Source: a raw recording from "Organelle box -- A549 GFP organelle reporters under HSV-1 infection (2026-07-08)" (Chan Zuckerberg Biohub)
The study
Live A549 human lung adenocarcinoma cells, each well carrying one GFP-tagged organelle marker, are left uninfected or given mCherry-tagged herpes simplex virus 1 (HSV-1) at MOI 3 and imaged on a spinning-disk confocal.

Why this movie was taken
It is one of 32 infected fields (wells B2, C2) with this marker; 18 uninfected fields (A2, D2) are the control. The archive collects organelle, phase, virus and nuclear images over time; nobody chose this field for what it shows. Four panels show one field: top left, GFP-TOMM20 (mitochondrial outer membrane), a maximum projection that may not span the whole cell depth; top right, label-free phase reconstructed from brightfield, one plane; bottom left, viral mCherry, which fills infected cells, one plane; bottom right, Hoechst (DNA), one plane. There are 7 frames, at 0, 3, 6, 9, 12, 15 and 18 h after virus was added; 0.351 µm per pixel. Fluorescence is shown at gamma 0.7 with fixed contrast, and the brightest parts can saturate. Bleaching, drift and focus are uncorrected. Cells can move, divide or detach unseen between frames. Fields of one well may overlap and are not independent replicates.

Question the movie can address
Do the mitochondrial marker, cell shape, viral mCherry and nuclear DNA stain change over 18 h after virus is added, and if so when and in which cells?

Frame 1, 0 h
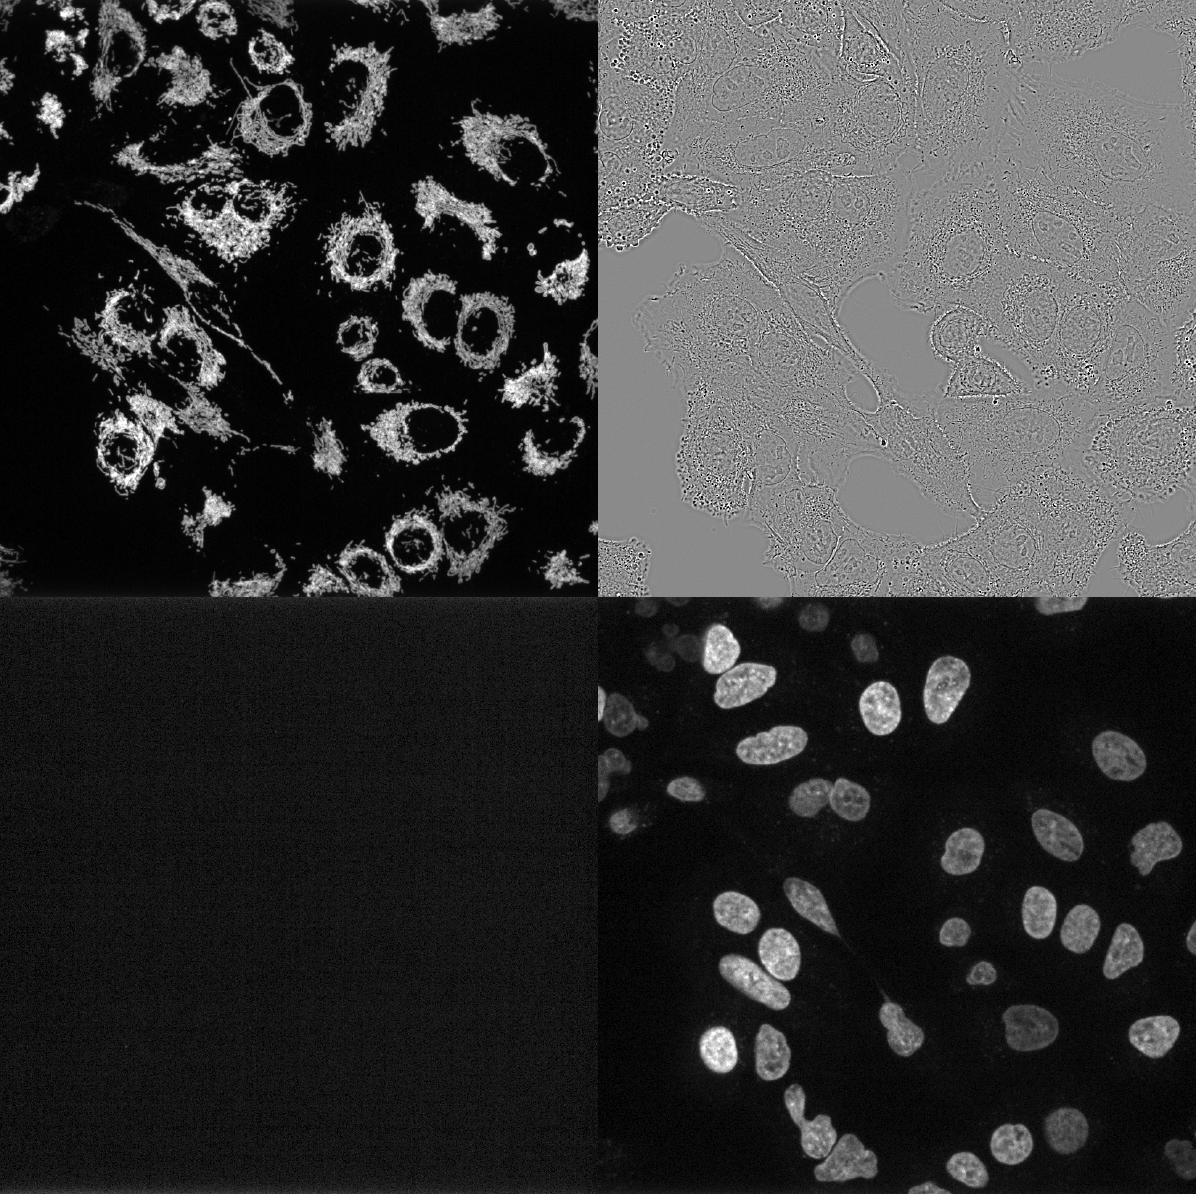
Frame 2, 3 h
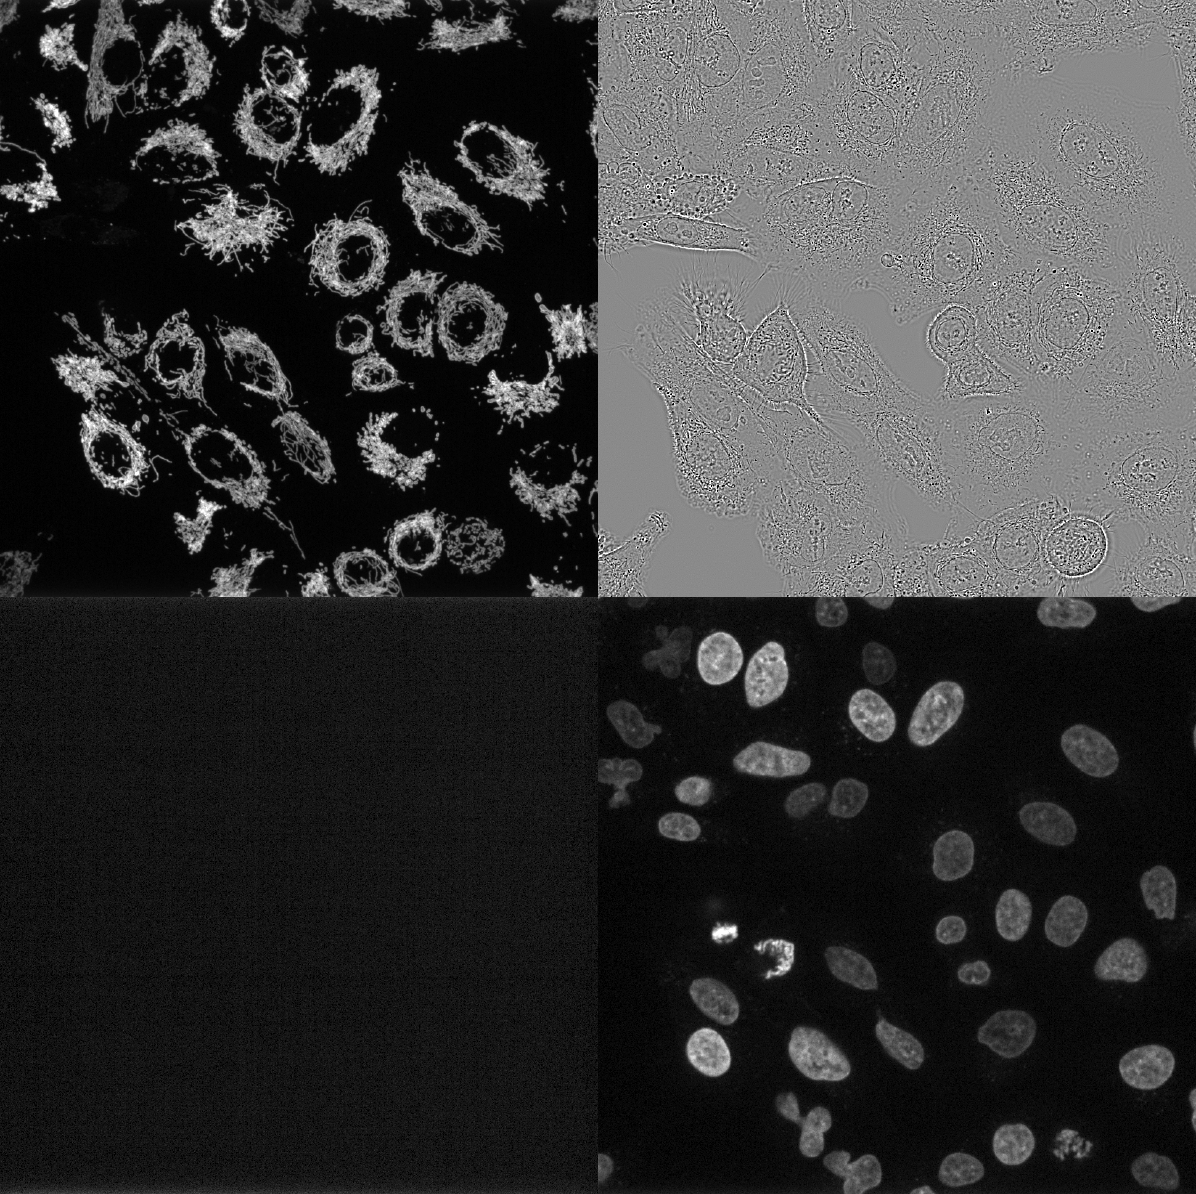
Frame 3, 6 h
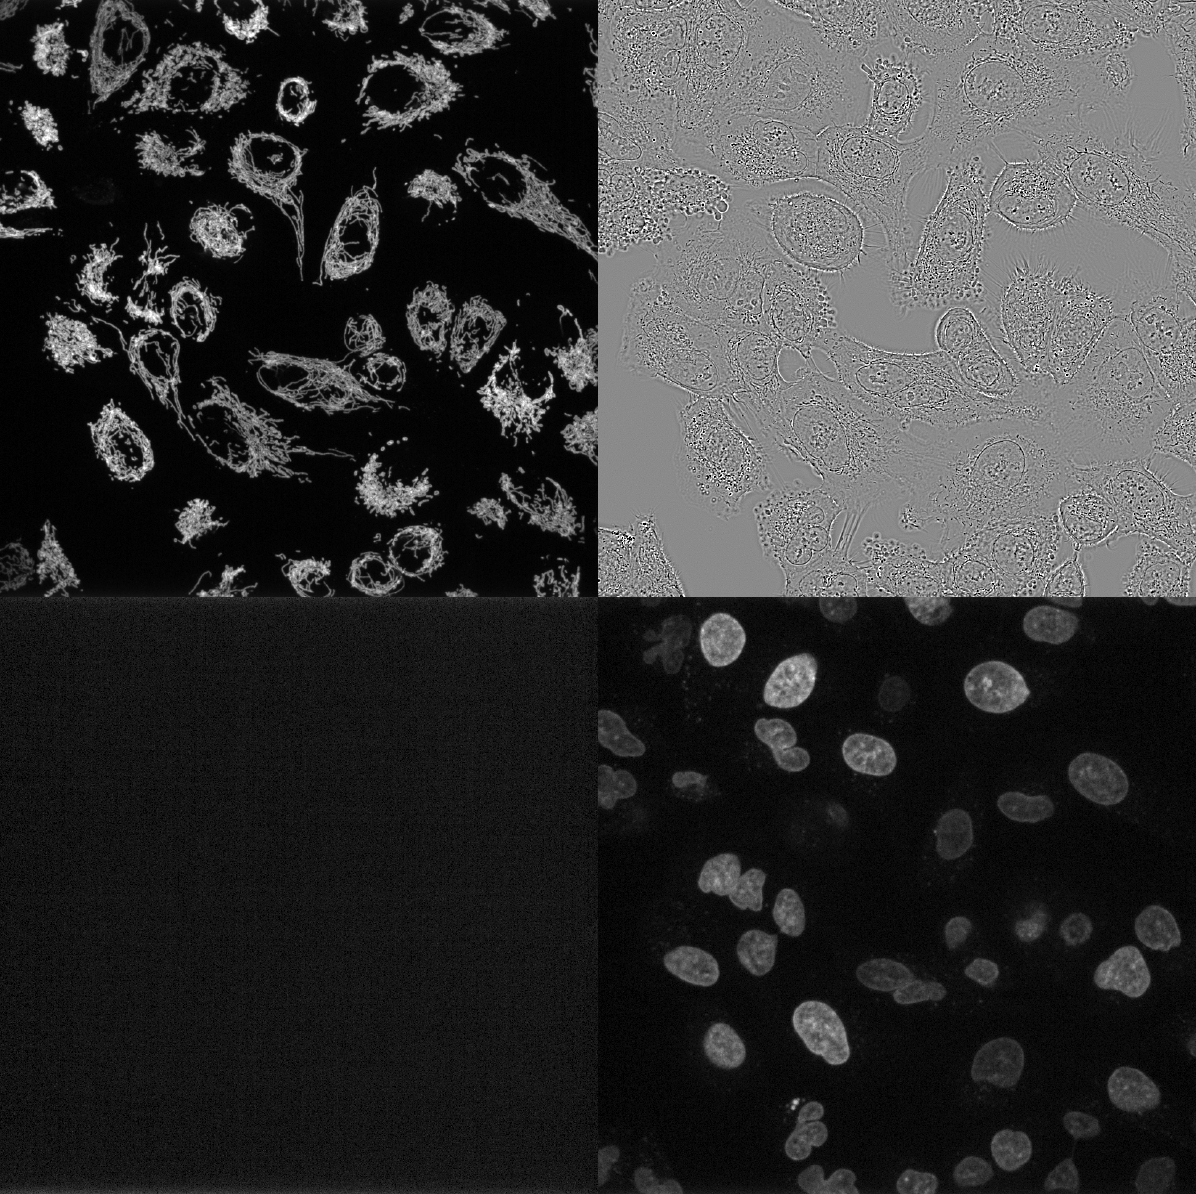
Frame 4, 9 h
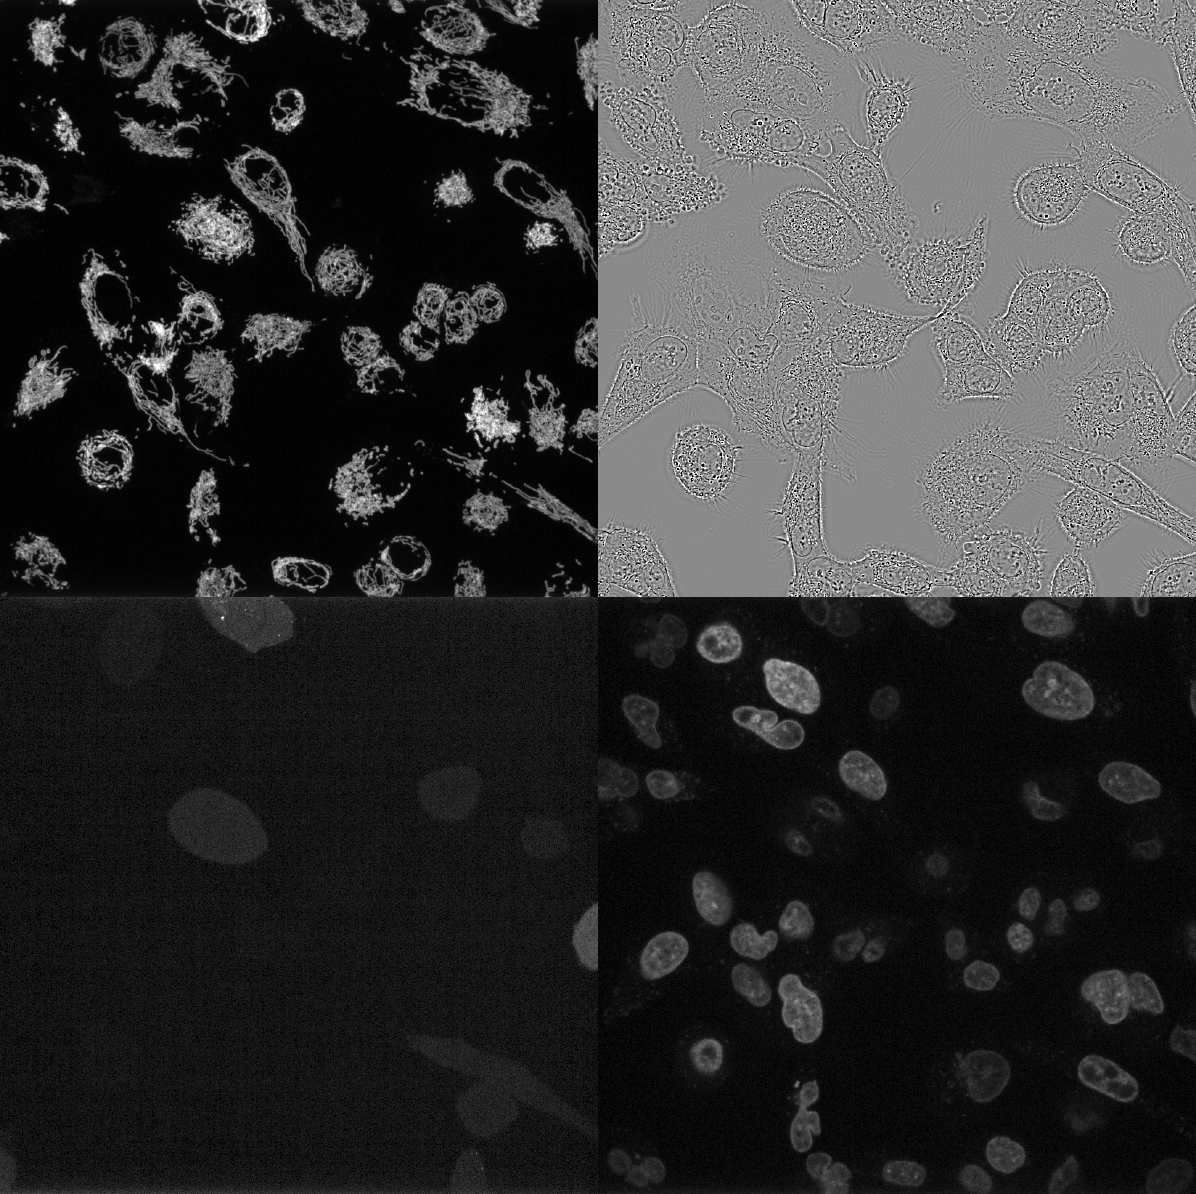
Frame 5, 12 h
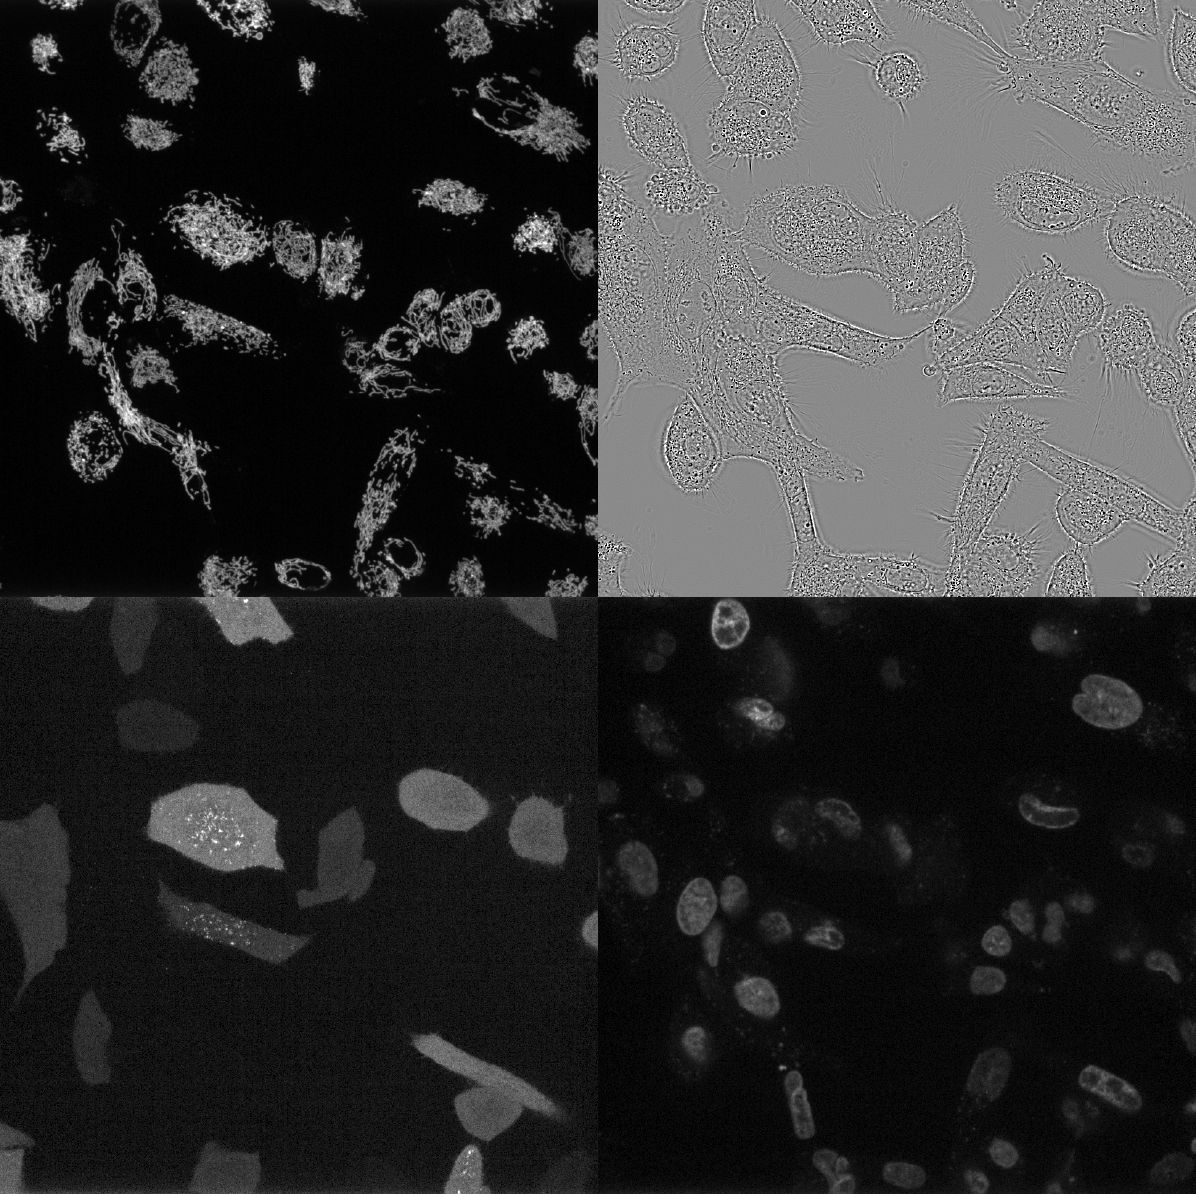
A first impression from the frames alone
Mitochondria lengthen and connect hours before the viral reporter appears, then shorten after it. Seen: at 3 and 6 h TOMM20-labelled mitochondria form longer, clearer threads than at 0 h while mCherry is at background; after 9 h many cells hold shorter pieces. The notes record no consistent lengthening over 0 to 3 h in three uninfected fields. Known: infection-induced elongation is reported in mouse fibroblasts (PMC11045090) and fragmentation in human monocytic cells (PMC8609356). Inference: one A549 culture may pass through both states, with an early hyperfused phase driven by incoming virus, innate signalling or translational stress and a later fission phase. Inoculum components could also cause the early part.

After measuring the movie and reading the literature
Mitochondria lengthen, then shorten, in virus-treated cells
In four of four virus-treated fields of lung cancer cells, mitochondria showed fewer free ends by 6 to 9 hours and then shorter pieces by 18 hours, which two untreated fields did not show over the same spans, but the early change is small and its cause was not tested.

What could not be tested comes first: there is no mock or inactivated inoculum in the record, cells were not tracked, and only a maximum projection is available. Cause and mechanism are therefore untested.

Mitochondria fuse and divide, and HSV-1 is reported to push that balance both ways: elongation in U2OS cells and fibroblasts, fragmentation in monocytic cells and keratinocytes. The first reader proposed that A549 cells pass through both.

The early step is real at field level but small. Free ends per length of skeleton fall by 6 h beyond bootstrap error in 3 of 3 infected fields tested and 0 of 2 uninfected; a fourth infected field moves the same way. Long segments increase in 2 of 3, not in B2_4. Cell by cell the rise is significant in 0 of 3 infected fields, and one uninfected field drifts upward too. At 3 h infected and uninfected fields cannot be told apart. Junctions do not increase, so 'connect' is not supported, and 'most cells' is too strong.

The late step is stronger. Segments shorten from 9 to 18 h in 3 of 3 infected fields and 0 of 2 uninfected, and in the fourth infected field. At 12 h regions with bright reporter have shorter segments than background regions in 3 of 3 fields; per cell, the correlation is significant in 4 of 12 field-times, from two of three fields, and vanishes by 18 h. In C2_7 the gradient is irregular. Free ends at 18 h stay below 0 h, and late junction counts rise, so overlap in rounding cells probably adds to the measured shortening, although separate short pieces are visible.

mCherry is at background through 6 h and present by 9 h. Elongation is measurable in the last negative frame; three-hour sampling gives no finer lead time.

Dimming and blurring both raise free ends, opposite to the early change; blur can lengthen segments, so length alone would not be safe. Projection, cell flattening and crowding remain contributors. Infected wells also began with fewer ends at 0 h.

There is no source paper. The nearest opened paper reports elongation at 6 h at MOI 3 in U2OS cells, still present at 16 h; another states that fragmentation follows after 18 h. What is left is a live A549 series, from two infected wells, in which shortening is evident by 15-18 h. That is a new case of a known kind, and passage of single cells through both states is an inference.

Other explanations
1. Inoculum, medium or well differences cause the early part (about 30%). For: begins before reporter; no mock stated; infected wells already had fewer ends at 0 h (66-71 v 77-78). Against: difference grows to 6-9 h; HSV-1 elongation is published.
2. Shape change, thinning or crowding exposes and aligns threads without fusion (about 40% as a contributor). For: alignment rises with length, spindle cells appear; brighter denser mitochondria have shorter segments at 9 h in 2 of 3 fields (rho -0.49, -0.47); junctions do not rise. Against: long coiled threads in round cells too; eccentricity v length rho only -0.16 to 0.31.
3. Maximum projection: overlapping threads at different heights look joined or crossed. Flattening could lengthen apparent segments; rounding could shorten them by adding crossings, and main-movie junctions do rise late (21.6 at 9 h to 27.5 at 18 h). So part of the late number may be overlap (about 30% contributor), though separate short pieces are visible at sparse cell edges.
4. Focus, bleaching, display (about 10% for the early part): length can rise with blur, but ends would rise, and they fall. Saturation <=0.0024 in the first five fields. Cannot explain within-frame reporter contrast.
5. Imaging toxicity (<10%): uninfected fields imaged the same way lack the field-level changes.
6. Background-red cells at 9-12 h are bystanders rather than early-stage (20%): red area grows 0.09 to 0.54 in the main movie, but cells were not tracked.

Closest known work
Nearest: PMC9262197 (opened at passages): HSV-1 in human U2OS, MOI 3 confocal caption reports more elongated mitochondria at 6 and 16 hpi; tomography shows elongation and branching. Same: human cells, MOI 3, elongation at 6 h. Differs: fixed, still elongated at 16 h, no shortening.
PMC7948757 (opened at passages): HSV-1 in HFF, TOM20, staged reporter virus; elongated networks at a late-gene stage; suggests RIG-I signalling. Fixed.
PMC11045090 (opened at passages): elongation at 4 hpi and increasing at 8; MEF length 2.0 to 2.8-2.9 µm at 8-12 hpi. Its discussion places fragmentation after 18 hpi, citing others, so the order elongation then fragmentation is already assembled in print.
PMC8609356 (opened at passages): fragmentation in THP-1 v heat-inactivated virus.
PMC6132932 (opened at passages): HaCaT fission from 2 h, no early elongation; opposes the early part.
PMC13585023 (preprint, opened at passages): HSV-1 inhibits fusion through OPA1 and MFN2; fits the late part only.
PMC12030837 (opening seen only): pseudorabies virus and mitofusins.
Left as new: the two steps in one live A549 series with shortening already by 15-18 h.

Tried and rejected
Ridge threshold 0.03 joined dense mitochondria into mats (skeleton overlay not visible, so I relied on synthetic filaments). At that threshold component length rises and ends keep falling to 18 h in infected fields, against fragmentation; I judged it merging, but report it. A 3 h effect was rejected. Early per-cell rise: 0 of 3 significant. Early gain in connections: not found. Reporter-length correlation at 18 h: absent in 3 of 3. Searches for an HSV-1-specific DRP1/US3 or hyperfusion mechanism gave none for early elongation.

